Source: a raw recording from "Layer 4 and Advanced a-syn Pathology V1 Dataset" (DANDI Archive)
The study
Alpha-synuclein preformed fibrils, which seed Lewy-like aggregates, were injected into mouse primary visual cortex (V1), and neuronal calcium was imaged there in vivo, in layer 4 at 3-6 months after injection and in another mouse line at an advanced stage of pathology. The files do not say whether this mouse received fibrils or was a control.

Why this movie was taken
It is one of many runs collected to follow V1 activity over months after injection; nobody chose it for what it shows. It is a visual stimulation run (labelled DG, read as drifting gratings) in a live Scnn1a-Cre:GCaMP8s mouse, 3 months after injection. Stimulus times are not stored. GCaMP8s, mainly in layer 4 excitatory neurons, brightens when they fire; it does not label aggregates. Left: two-photon fluorescence, fixed contrast. Right: same field, dF/F above each pixel's 30th percentile in this clip, 0% (black) to +121% (white); fine speckle is noise, embossed edges are tissue motion. Imaged at 10 Hz, 4 raw frames averaged per movie frame (0.4 s apart); 59.6 s excerpt (raw frames 89-688 of 1500). Frames rigidly aligned and smoothed; bleaching not corrected. Scale not recorded; orientation may be rotated or mirrored.

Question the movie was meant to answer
Which labelled cells in this field change in calcium signal during the run, when, and how are the changes distributed across cells and time?

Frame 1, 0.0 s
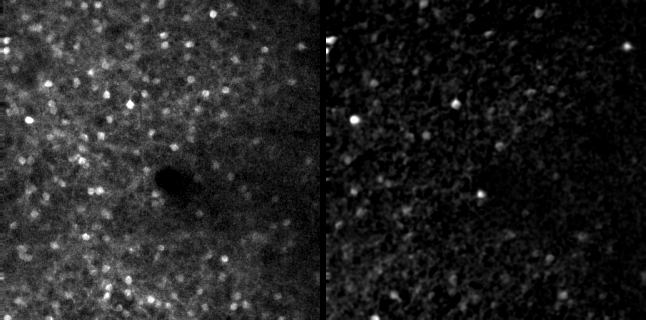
The field is a sheet of layer 4 excitatory neurons in V1, seen as scattered GCaMP8s-filled somata in a hazy neuropil of dendrites and axons. These cells receive the main visual input from the thalamus, amplify it through recurrent connections, are held in check by inhibitory neurons, and pass it mostly to layer 2/3. When a cell fires, calcium enters through voltage-gated channels and GCaMP8s brightens within tens of milliseconds, then fades more slowly, so each 0.4 s frame pools spikes rather than resolving them. Drifting gratings would be expected to recruit different cells by orientation and direction. The wider study asks whether seeded alpha-synuclein alters such activity, but this mouse's treatment is unknown and aggregates are unlabelled.

At the start, activity is sparse: a few well-separated somata stand far above their own baselines, including one bordering the dark oval, probably a blood vessel, while perhaps a dozen or more rise weakly. Many cells bright in raw fluorescence barely register in dF/F, so their brightness probably reflects indicator level or a steady calcium load rather than a transient. Labelling thins and dims on the side beyond the vessel, where responses will be harder to detect. Whether the active cells are answering a grating or firing spontaneously cannot be told.

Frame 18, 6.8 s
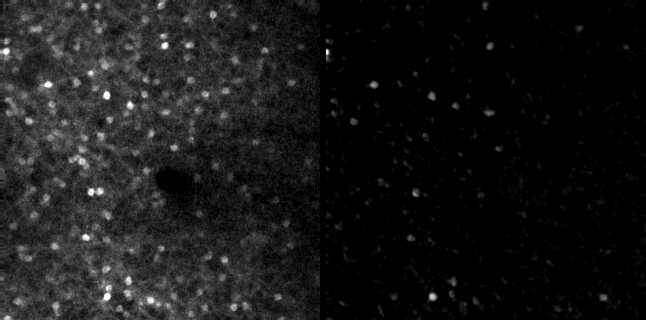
Layer 4 activity passes from one small set of neurons to another rather than rising across the population. The vessel-border cell and another early responder dim by 1.2 s, while a third stays bright to 2.8 s. A diffuse rise across the neuropil on the densely labelled side, strongest toward one corner at 1.2 s, accompanies two bright somata there. That haze lasts until about 2.4 s and largely subsides by 3.2 s, while another isolated soma peaks at 2.4-2.8 s; it probably reflects many dendrites and axons active together, though slight tissue movement could contribute. A second, weaker haze rise spans about 4.4-6.0 s.

Individual cells keep different time courses. One of the corner pair dips at 3.2 s, is bright again at 4.4-5.6 s and remains among the strongest at 6.8 s, which suggests renewed firing, since decay alone cannot raise the signal; its partner fades. A different cell appears sharply at 5.6 s and has weakened by 6.8 s.

By 6.8 s the background is at its lowest so far and most somata are weak, suggesting a lull in shared input. Staggered timing fits differently tuned cells driven in turn, but also spontaneous firing.

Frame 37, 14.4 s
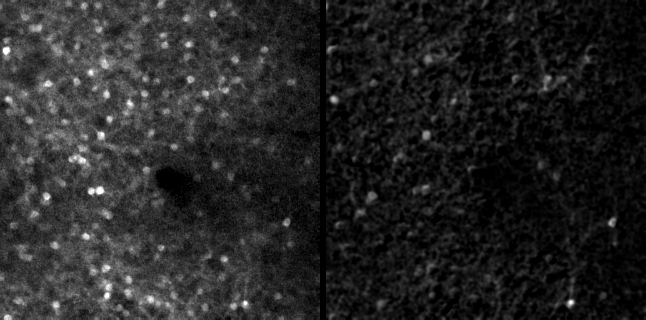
Layer 4 now shows sustained firing in a few cells as well as brief recruitment. One neuron near the edge of the densely labelled side, which had a first transient at 4.0-4.8 s and was weak at 6.8 s, is bright again by 8.0 s and stays up through 14.4 s. GCaMP8s decays within about a second in other work, so this cell probably kept firing or fired in repeated bursts. The earlier corner cell holds until 9.2 s, then weakens; another soma rises by 10.4 s and weakens from 12.0 s.

The background nearly empties at 12.4-13.2 s, lower than the lull at 6.8 s, then climbs in steps from 13.6 to 14.4 s. One sparsely labelled-side neuron rises with it from 13.6-14.0 s, and a second jumps within one sampling step at 14.4 s; thin processes beside them could be dendrites carrying calcium. A shared input or a new grating could recruit them together. The embossing at 14.4 s marks a small sideways tissue displacement, which can create false processes and edges but would not brighten the whole field, so the broad rise probably includes real activity.

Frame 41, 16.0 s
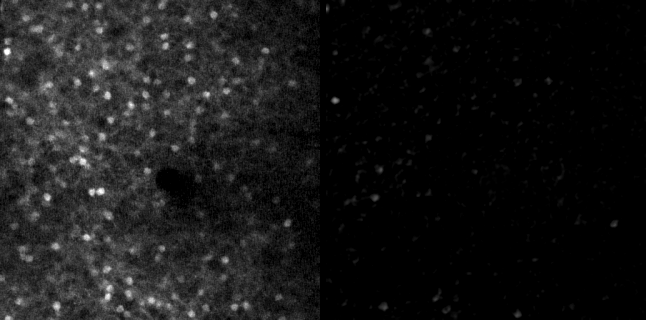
Layer 4 falls from the brief co-activation into a lull, with its neurons leaving at different rates. Of the two sparsely labelled-side cells that rose by 14.4 s, one is nearly gone by 14.8 s, while the other stays bright through 15.2 s and is weak by 16.0 s. A soma on the densely labelled side fades by 15.2 s, just as another peaks and then declines, so the cells were not simply sharing one decay. The edge neuron active since 8.0 s still stands out at 16.0 s, though dimmer, consistent with continued firing.

The first cell's abrupt loss, with its process, coincides with the embossing clearing, so movement probably exaggerated its earlier rise and the process may not mark dendritic calcium. The haze holds through 14.8 s, drops by more than half at 15.2 s and nearly vanishes at 16.0 s, even where labelling is sparse. Shared input may have waned, but a small focus change could deepen this apparent silence.

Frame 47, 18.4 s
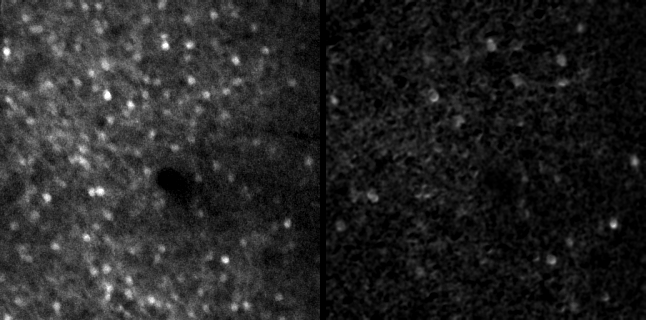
Layer 4 leaves the lull as a broad background rise and a staggered set of cells, not one synchronous burst. Haze appears at 16.8 s mainly on one half of the field and covers nearly all of it by 17.6 s. This probably includes renewed shared input to the neuropil, but embossing at 17.6 s means movement may contribute, so its apparent spread need not be a travelling wave.

Individual somata make the stronger case for firing. One at the far edge of the sparsely labelled side is bright from 17.2 to 18.0 s, then dims slightly. Another on that side strengthens from 17.2 s to become one of the brightest at 18.4 s; it is the cell that outlasted its partner after 14.4 s, and so was recruited again. A further soma peaks at 17.6 s and is gone by 18.4 s. Others rise by 18.0 s, and one appears sharply at 18.4 s, brighter along one side, so movement probably adds to its apparent response. The long-active edge neuron stays bright from 16.4 to 18.0 s and dims only at 18.4 s, so it probably keeps firing while these join.

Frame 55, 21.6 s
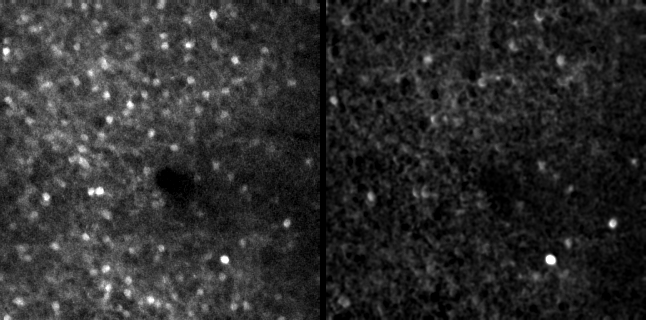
Layer 4 again narrows to a few active neurons as shared background falls, and then one cell mounts the strongest response so far on the sparsely labelled side. Haze peaks at 18.8 s, thins by 19.6 s and partly returns at 20.0 s. A densely labelled-side soma and the edge neuron active since 8.0 s both strengthen to a peak at 20.0 s and then dim, so that edge neuron has kept firing, or fired in repeated bursts, for about 12 s. A sparsely labelled-side cell peaks at 18.8 s and stays moderately raised, while its neighbour, weak through 20.0 s, rises by 20.4 s and reaches the display ceiling by 21.2-21.6 s. That build-up, also clear in raw fluorescence, probably reflects a burst or sustained firing. The far-edge cell bright at 18.4 s dips at 19.2-20.0 s and recovers to a new high at 21.6 s, so it probably fired again.

A broad rise follows at 21.6 s. Crescents show some sideways movement, so weak responses are less certain, but the raw fluorescence of the whole field rises too. Most of the dark discs hold their own baseline while their surroundings brighten, as expected of neurons that stay silent in active neuropil.

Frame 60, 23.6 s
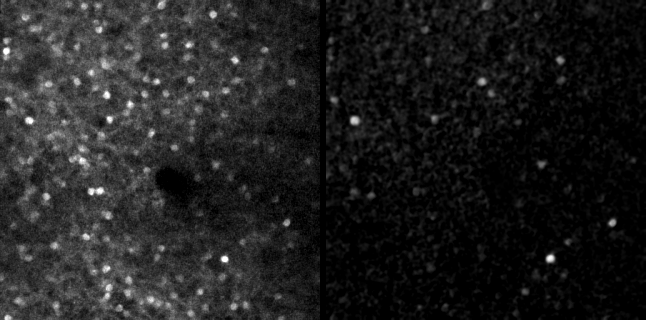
Layer 4 adds new active neurons as the shared background rises to a peak at 22.4 s, then keeps several of them bright after it drops away. The strongest cell of 21.6 s stays near the display ceiling through 23.2 s and only then dims slightly, and the other bright soma on the sparsely labelled side peaks again at 22.8 s, longer than a single burst would be expected to last, so both probably kept firing.

Recruitment is staggered. One densely labelled-side neuron is bright by 22.0 s and fades after 22.8 s. Another, near the edge, jumps from faint at 22.4 s to one of the brightest at 22.8 s, also in raw fluorescence, and remains strong at 23.6 s. A third, between them, peaks only at 22.8 s, while a cell beyond the vessel rises from 22.0 s and has weakened by 23.6 s.

The embossing largely clears by 22.8 s, so these compact somata are better evidence of firing than the crescents at 21.6 s. The haze drops sharply at 23.2-23.6 s while somata stay sharp, probably because shared input wanes.

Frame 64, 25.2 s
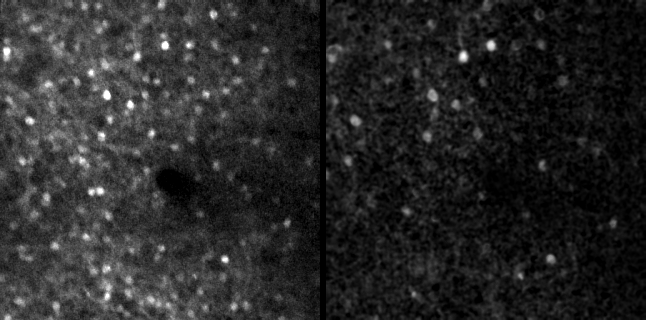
Layer 4 activity shifts from the strongly active pair on the sparsely labelled side to a new group among the densely labelled neurons. The pair's brighter cell stays high through 24.4 s, then drops clearly by 24.8 s, while its companion fades steadily, so the sustained firing inferred earlier has probably ended or slowed. The near-edge neuron recruited at 22.8 s outlasts both, dimming only at 25.2 s.

Recruitment is again stepwise. One soma, faint at 24.0 s, is bright from 24.4 s onward. Its neighbour is weak at 24.8 s and about as bright by 25.2 s, also in raw fluorescence, which favours a fresh burst; the thin process leaving it is probably a dendrite. Nearby cells rise more weakly at 24.8-25.2 s.

Shared input may be returning, as the haze rises from 24.0 s. However, crescents and stretched somata at 24.8-25.2 s indicate movement, making the weaker responses and the process less certain evidence of calcium entry.

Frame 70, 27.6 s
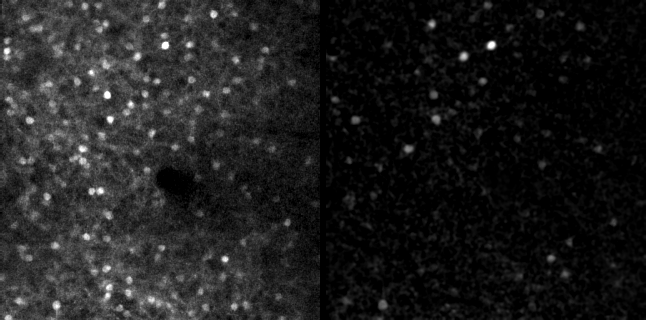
Layer 4 recruits one of its widest groups so far as shared background rises, then quiets while one neuron keeps firing. Of the two densely labelled-side cells bright at 25.2 s, one stays near the display ceiling through 27.6 s, more than 3 s in all, so it probably fired repeatedly. Its partner holds until about 26.4 s, then dims steadily. The partner's thin process is already lost at 25.6 s while its soma is still bright, which weakens a dendritic reading.

Three other somata brighten together by 26.0 s, stay strong at 26.4 s and then decline gradually. The haze peaks at 26.4 s, about 4 s after its last maximum and at the spacing of the maxima near 14.8, 18.8 and 22.4 s. That regularity fits a repeated grating better than random network events, though stimulus times are not stored. Embossing at 25.6 s shows movement, but these compact responses outlast it and probably include real firing.

The background collapses by 27.2-27.6 s, yet a soma near the densely labelled edge first appears at 27.2 s and persists. That cell's rise against the falling haze favours independent recruitment over a field-wide change.

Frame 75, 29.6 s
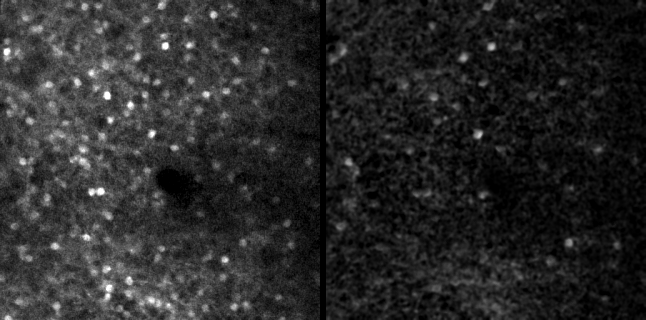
Layer 4 passes through another near-empty lull, almost as low as that at 12.4-13.2 s, then recruits a few new neurons as shared background returns. At 28.0-28.4 s the haze is almost absent, yet the long-active cell still stands out; it dims gradually through 29.6 s, suggesting its firing is slowing or has ended. The cell first seen at 27.2 s probably kept firing through 28.4 s, then falls sharply by 28.8 s.

A soma between the densely labelled cells and the vessel is faint at 28.8 s and among the strongest responders by 29.2-29.6 s, also brightening in raw fluorescence, so it probably began a fresh burst. A vessel-border cell and one on the sparsely labelled side stand out only at 29.6 s, less securely.

The haze climbs from 28.8 s, consistent with returning shared input. Somata stand out as sharply at 28.0 s as at 29.2 s, so a loss of focus is unlikely to explain the lull. However, streaked somata at 28.4 s, and crescents around two steadily bright neighbours at 29.2 s, indicate some sideways movement, so those neighbours need not have fired.

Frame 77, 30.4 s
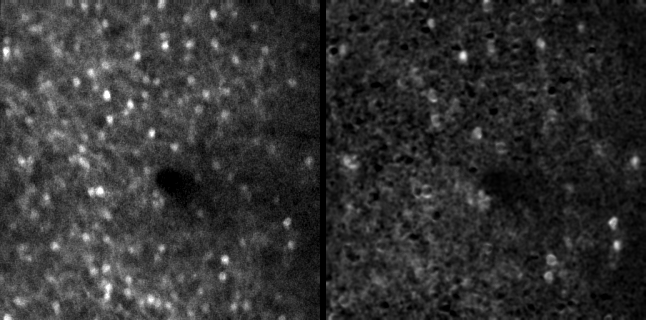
Layer 4 shifts its clearest activity to neurons at the far edge of the sparsely labelled side as shared background rises. One cell there, faint at 29.6 s, is near the display ceiling by 30.0 s and still strong at 30.4 s, while its close neighbour stands out only at 30.4 s. Both also brighten in raw fluorescence, so they probably began separate, staggered bursts. A third edge cell is up in both frames.

Earlier responders leave at different rates. The soma between the densely labelled cells and the vessel fades after 29.6 s without vanishing. The less secure sparsely labelled-side cell persists at 30.0 s, favouring a real transient, but is lost by 30.4 s.

By then the haze is at its highest so far, again about 4 s after the previous maximum, which supports shared input from a repeated stimulus. Somata blur slightly, so some movement is likely and may hasten that apparent loss and create the rimmed pair nearby. The many dark discs, however, mostly keep their own baseline in raw fluorescence while their surroundings brighten, as silent somata in active neuropil would. One compact densely labelled soma that brightens sharply at 30.4 s, also in raw fluorescence, probably fired.

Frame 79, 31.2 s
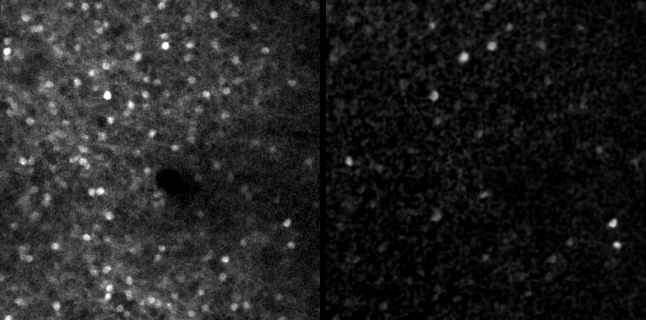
Layer 4 loses most of its shared background while a small set of neurons keeps firing or newly joins. The haze drops by 30.8 s and is down to about a third of its peak at 31.2 s, yet the two sparsely labelled-side edge neurons stay among the strongest responders, as does the compact densely labelled soma of 30.4 s, so all three probably sustained their bursts. The third edge cell fades steadily and is nearly lost.

Two densely labelled neurons rise against the falling background. One, near the compact soma, is the long-active cell of 24.4-29.6 s; it returns to its earlier level after the blurred frame at 30.4 s, so its apparent rise may be recovery of focus. The other is weak until 30.8 s, then strengthens by 31.2 s, which favours independent recruitment. Further somata brighten briefly at 30.8 s and fade.

The dark discs largely clear and the rimmed pair vanishes at 30.8 s. The discs would clear as the surrounding neuropil dims, even without movement, whereas the pair's rims more probably marked movement than firing. Waning shared input is the likelier cause of the falling haze, since somata return to focus as it falls.

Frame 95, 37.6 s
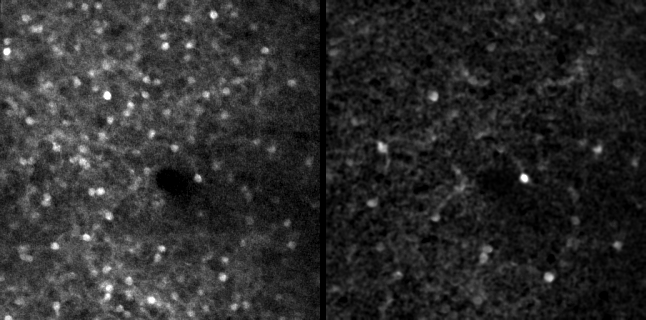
Layer 4 sinks into its longest quiet spell so far, then re-recruits neurons from a largely new set. From 32.4 to 34.0 s the background is almost absent, about as low as at 12.4-13.2 s. The bursts of 31.2 s die away at different rates: the compact soma fades early, while an edge cell and a densely labelled neuron linger.

At 34.8 s the haze returns briefly, about 4 s after its last maximum, and several somata on both sides brighten with it, including the far-edge neuron of 30.4 s and another densely labelled-side neuron near the edge. Most fade by 35.6 s, as expected of a short shared drive. The haze spreads again from 36.4 s. One soma remains modestly active from 34.4 s, and a neighbour joins it by 37.6 s. A vessel-border cell, undetectable at 36.4 s, is up by 37.2 s and reaches the display ceiling at 37.6 s, also in raw fluorescence, favouring a strong burst. Other somata brighten on both sides.

A branching process near the vessel, probably a dendrite, appears only at 37.6 s. It could carry calcium, but curved edges nearby suggest tissue movement brought it into focus.

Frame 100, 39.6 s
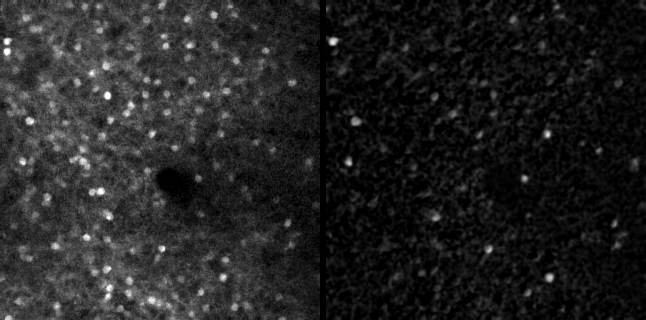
Layer 4 keeps a few bursts going as its shared background swells and then falls, and new neurons join during the fall. The vessel-border cell holds at the display ceiling through 38.0 s, then dims in steps but remains visible at 39.6 s, consistent with firing that tapers off. Another soma, on the same side of the vessel, stays strong throughout, so it probably kept firing. A densely labelled-side cell bright at 37.6 s is nearly gone by 39.2 s, while an edge neuron rises to a peak at about 38.8 s.

The haze peaks at about 38.4 s, keeping the spacing of roughly 4 s, and has fallen by more than half by 39.6 s. Against that decline, a corner neuron appears at 39.2 s and is bright by 39.6 s, also in raw fluorescence, and a soma beyond the vessel stands out at 39.6 s, favouring independent recruitment.

The branching process breaks up by 38.4 s while the haze remains, favouring movement over dendritic calcium. Rimmed somata at 38.4-38.8 s could reflect nuclear exclusion or residual movement.

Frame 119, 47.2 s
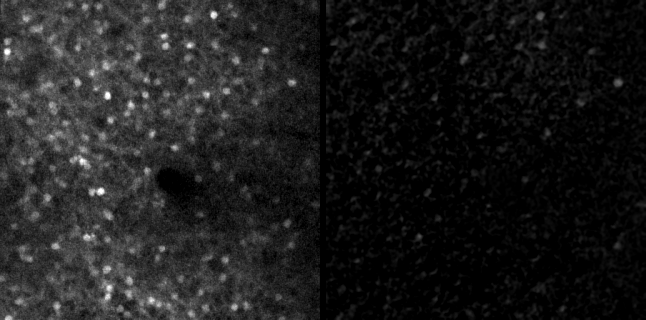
Layer 4 drops into another near-silent spell, then recruits two small groups in turn. Most somata active at 39.6 s, including the corner neuron and those around the vessel, are faint or gone by 40.8 s, so their bursts probably ended within about a second.

From 41.6 s two neurons, one near the border with sparse labelling, stand out against a thin background, with a third, one of a close pair, nearer the vessel's level. The strongest stays bright through 43.2 s and is only dimmer at 44.8 s, also in raw fluorescence, favouring sustained or repeated firing. Its companion declines gradually, while the pair cell is lost by 43.6 s. Haze joins them at 42.4-42.8 s and subsides by 44.0 s, perhaps brief shared input.

At 45.6 s at least four neurons in one part of the sparsely labelled side brighten together, one of them near the display ceiling, with haze raised mainly around them. This suggests a local drive rather than a field-wide one. Streaked somata show movement then and at 46.0 s, but two of these cells remain visible at 46.4 s, favouring real firing. An edge cell of the group stays faintly raised at 47.2 s.

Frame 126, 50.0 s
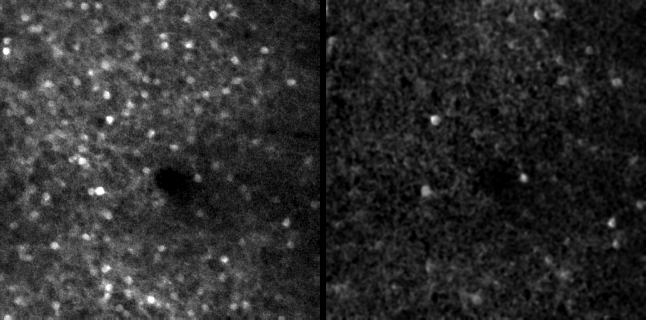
Layer 4 falls almost completely silent, then starts a new episode in which a few neurons precede most of the shared rise. The edge cell active at 47.2 s persists through 48.0 s but is nearly gone by 48.8 s, when almost every neuron sits near or below its baseline, the quietest moment so far. Raw somata stay visible then, so the tissue was not lost from view, though a small focus shift could deepen the silence.

At 49.2 s one densely labelled soma rises faintly as haze begins in one part of the field. By 49.6 s it and a vessel-border cell are clearly up, and both hold at 50.0 s. Another densely labelled neuron, undetectable at 49.6 s, is then among the brightest, also in raw fluorescence, favouring a fresh burst. Two far-edge cells on the sparsely labelled side strengthen over the same step.

By 50.0 s the haze covers the field but spares the vessel, consistent with renewed neuropil input. Scattered dark discs mostly keep their own baseline in raw fluorescence and somata stay sharp, so the discs probably mark silent neurons rather than movement.

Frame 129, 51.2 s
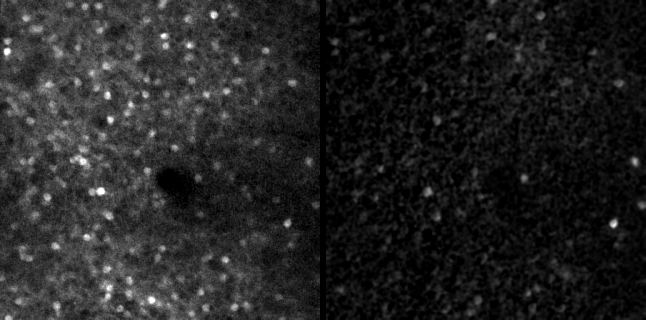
Layer 4 keeps firing in a small group, with its strongest response moving to the sparsely labelled far edge, before shared background falls away. One edge neuron strengthens from 50.0 s to near the display ceiling by 50.4-50.8 s and is still the brightest at 51.2 s. A second, faint at 50.0 s, is clearly up by 50.4 s, also in raw fluorescence, and stays so through 51.2 s, favouring a fresh, sustained burst. The first neuron's close companion fades by 50.8 s, so these neighbours do not share one time course.

On the densely labelled side, the cell brightest at 50.0 s fades steadily, as expected after a burst ends. The other peaks at 50.8 s and dims only at 51.2 s, while the vessel-border cell declines more slowly, so both probably fired for longer.

The haze peaks at 50.4 s and persists through 50.8 s, then falls by more than half within one step. Somata are sharp at 50.8 s, and most dark discs keep their own baseline in raw fluorescence, so waning shared input is likelier than a focus shift.

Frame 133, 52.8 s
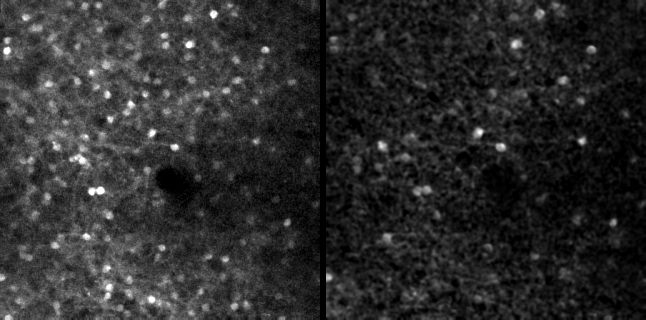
Layer 4 dips into a brief lull of about a second, then recruits a largely new set of neurons in staggered steps. At 51.6-52.0 s the background is about a third of its peak and the far-edge companion and vessel-border cell fade, whereas the strongest edge neuron dims but stays visible through 52.8 s, so it probably keeps firing at a lower rate.

By 52.4 s haze returns, mainly on the densely labelled side, as several somata there rise together. One cell still dimming from the last episode brightens again beside its immediate neighbour, which also gains in raw fluorescence, so the touching pair was probably recruited together. By 52.8 s a soma near the vessel strengthens and a different cell close to the vessel jumps from faint to among the brightest, both also in raw fluorescence, favouring fresh bursts.

Shared input probably resumed. Thin horizontal streaks hint at brief movement within the scan, which could inflate the weaker responses, but somata are sharp at 52.8 s and most dark discs keep their own raw baseline, as silent cells in active neuropil would.

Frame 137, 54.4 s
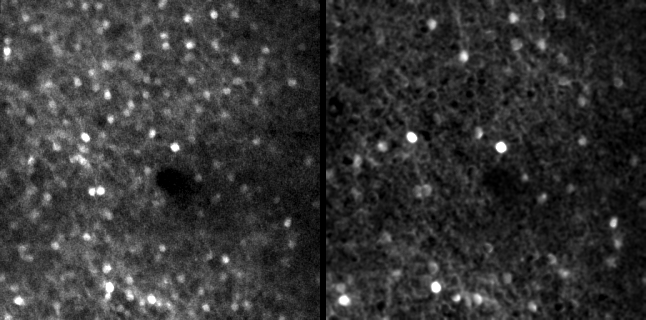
Layer 4 mounts its broadest activity so far, with a few neurons joining in turn and firing on while the shared background rises to its highest level of the clip so far. The cell close to the vessel that jumped at 52.8 s strengthens to the display ceiling by 53.2-53.6 s and stays there. A densely labelled neuron, moderate at 53.2 s, and another that was barely detectable then both reach the ceiling at 53.6 s and hold through 54.4 s; a third follows from 54.0 s. Three of the four also brighten in raw fluorescence, where the fourth is already saturated, so they probably fire repeatedly, since single brief bursts would already be fading.

Other cells follow different courses. The soma near the vessel and the touching pair weaken, while the persistent far-edge neuron brightens again at 53.6-54.0 s, suggesting renewed firing.

The haze peaks at 54.4 s, about 4 s after its maximum at 50.4 s, again fitting repeated shared drive. Two more densely labelled somata stand out then, one with a thin process, probably a dendrite. Slight blurring makes that process weaker evidence of calcium entry than the sustained somata.

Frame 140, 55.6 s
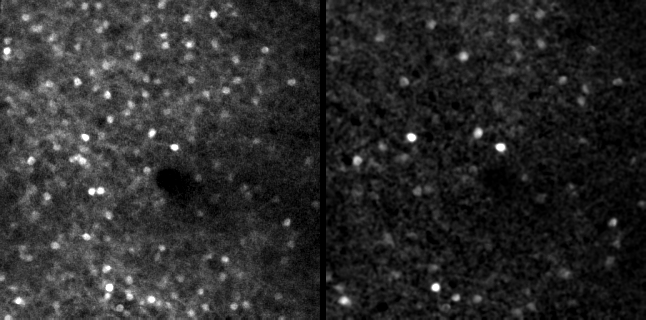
Layer 4 keeps a small core of neurons firing while shared background drains away in steps and weaker cells drop out. The cell close to the vessel and the three densely labelled neurons strongest at 54.4 s remain very bright through 55.6 s, shrinking or dimming only slightly. The first has been near the display ceiling for about 2 s, so it probably keeps receiving drive rather than decaying from one burst.

The soma near the vessel, which had weakened, strengthens at 54.8-55.2 s and holds, suggesting renewed firing. A densely labelled-side neuron also becomes clearer from 54.8 s and brightens in raw fluorescence, although a dark disc beside it means movement may contribute. Meanwhile the touching pair fades and the far-edge neuron dims.

The thin process noted at 54.4 s is lost by 54.8 s while its soma stays bright, weakening my dendritic reading. The haze falls over about a second, consistent with waning shared input, though settling tissue could add to it.

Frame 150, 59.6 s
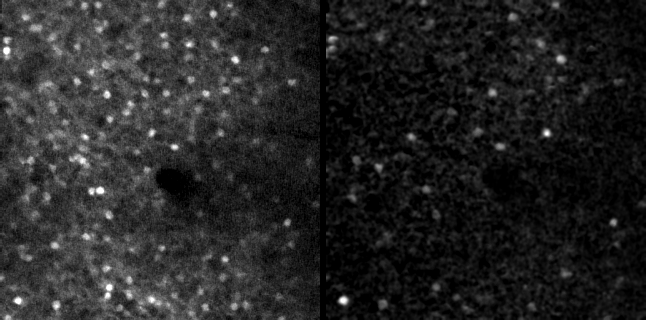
Layer 4 lets its sustained core run down neuron by neuron while others take over, so the clip ends in turnover rather than a common shutdown. Of the four strongest neurons at 55.6 s, one densely labelled cell fades from 56.4 s. The cell close to the vessel and another stay bright through 57.6 s, then decline to weak by 59.6 s, so their firing probably tapered off. The fourth, in the corner, strengthens to 58.4 s and remains bright, suggesting continued drive.

New responses are staggered. The far-edge neuron brightens again at 57.6-58.4 s. A soma in the more thinly labelled part rises from 57.6 s, peaks near 58.8 s and persists. A soma near the border with sparse labelling, undetectable at 58.8 s, is bright by 59.6 s, also in raw fluorescence, favouring a fresh burst against the falling background.

Haze swells from 57.6 s to a maximum at 58.4 s, about 4 s after the last, and falls by about half by 59.6 s. That timing favours shared input. Somata blur and some discs drop below baseline at 58.0-58.4 s, however, so movement is real here and makes weaker responses uncertain.

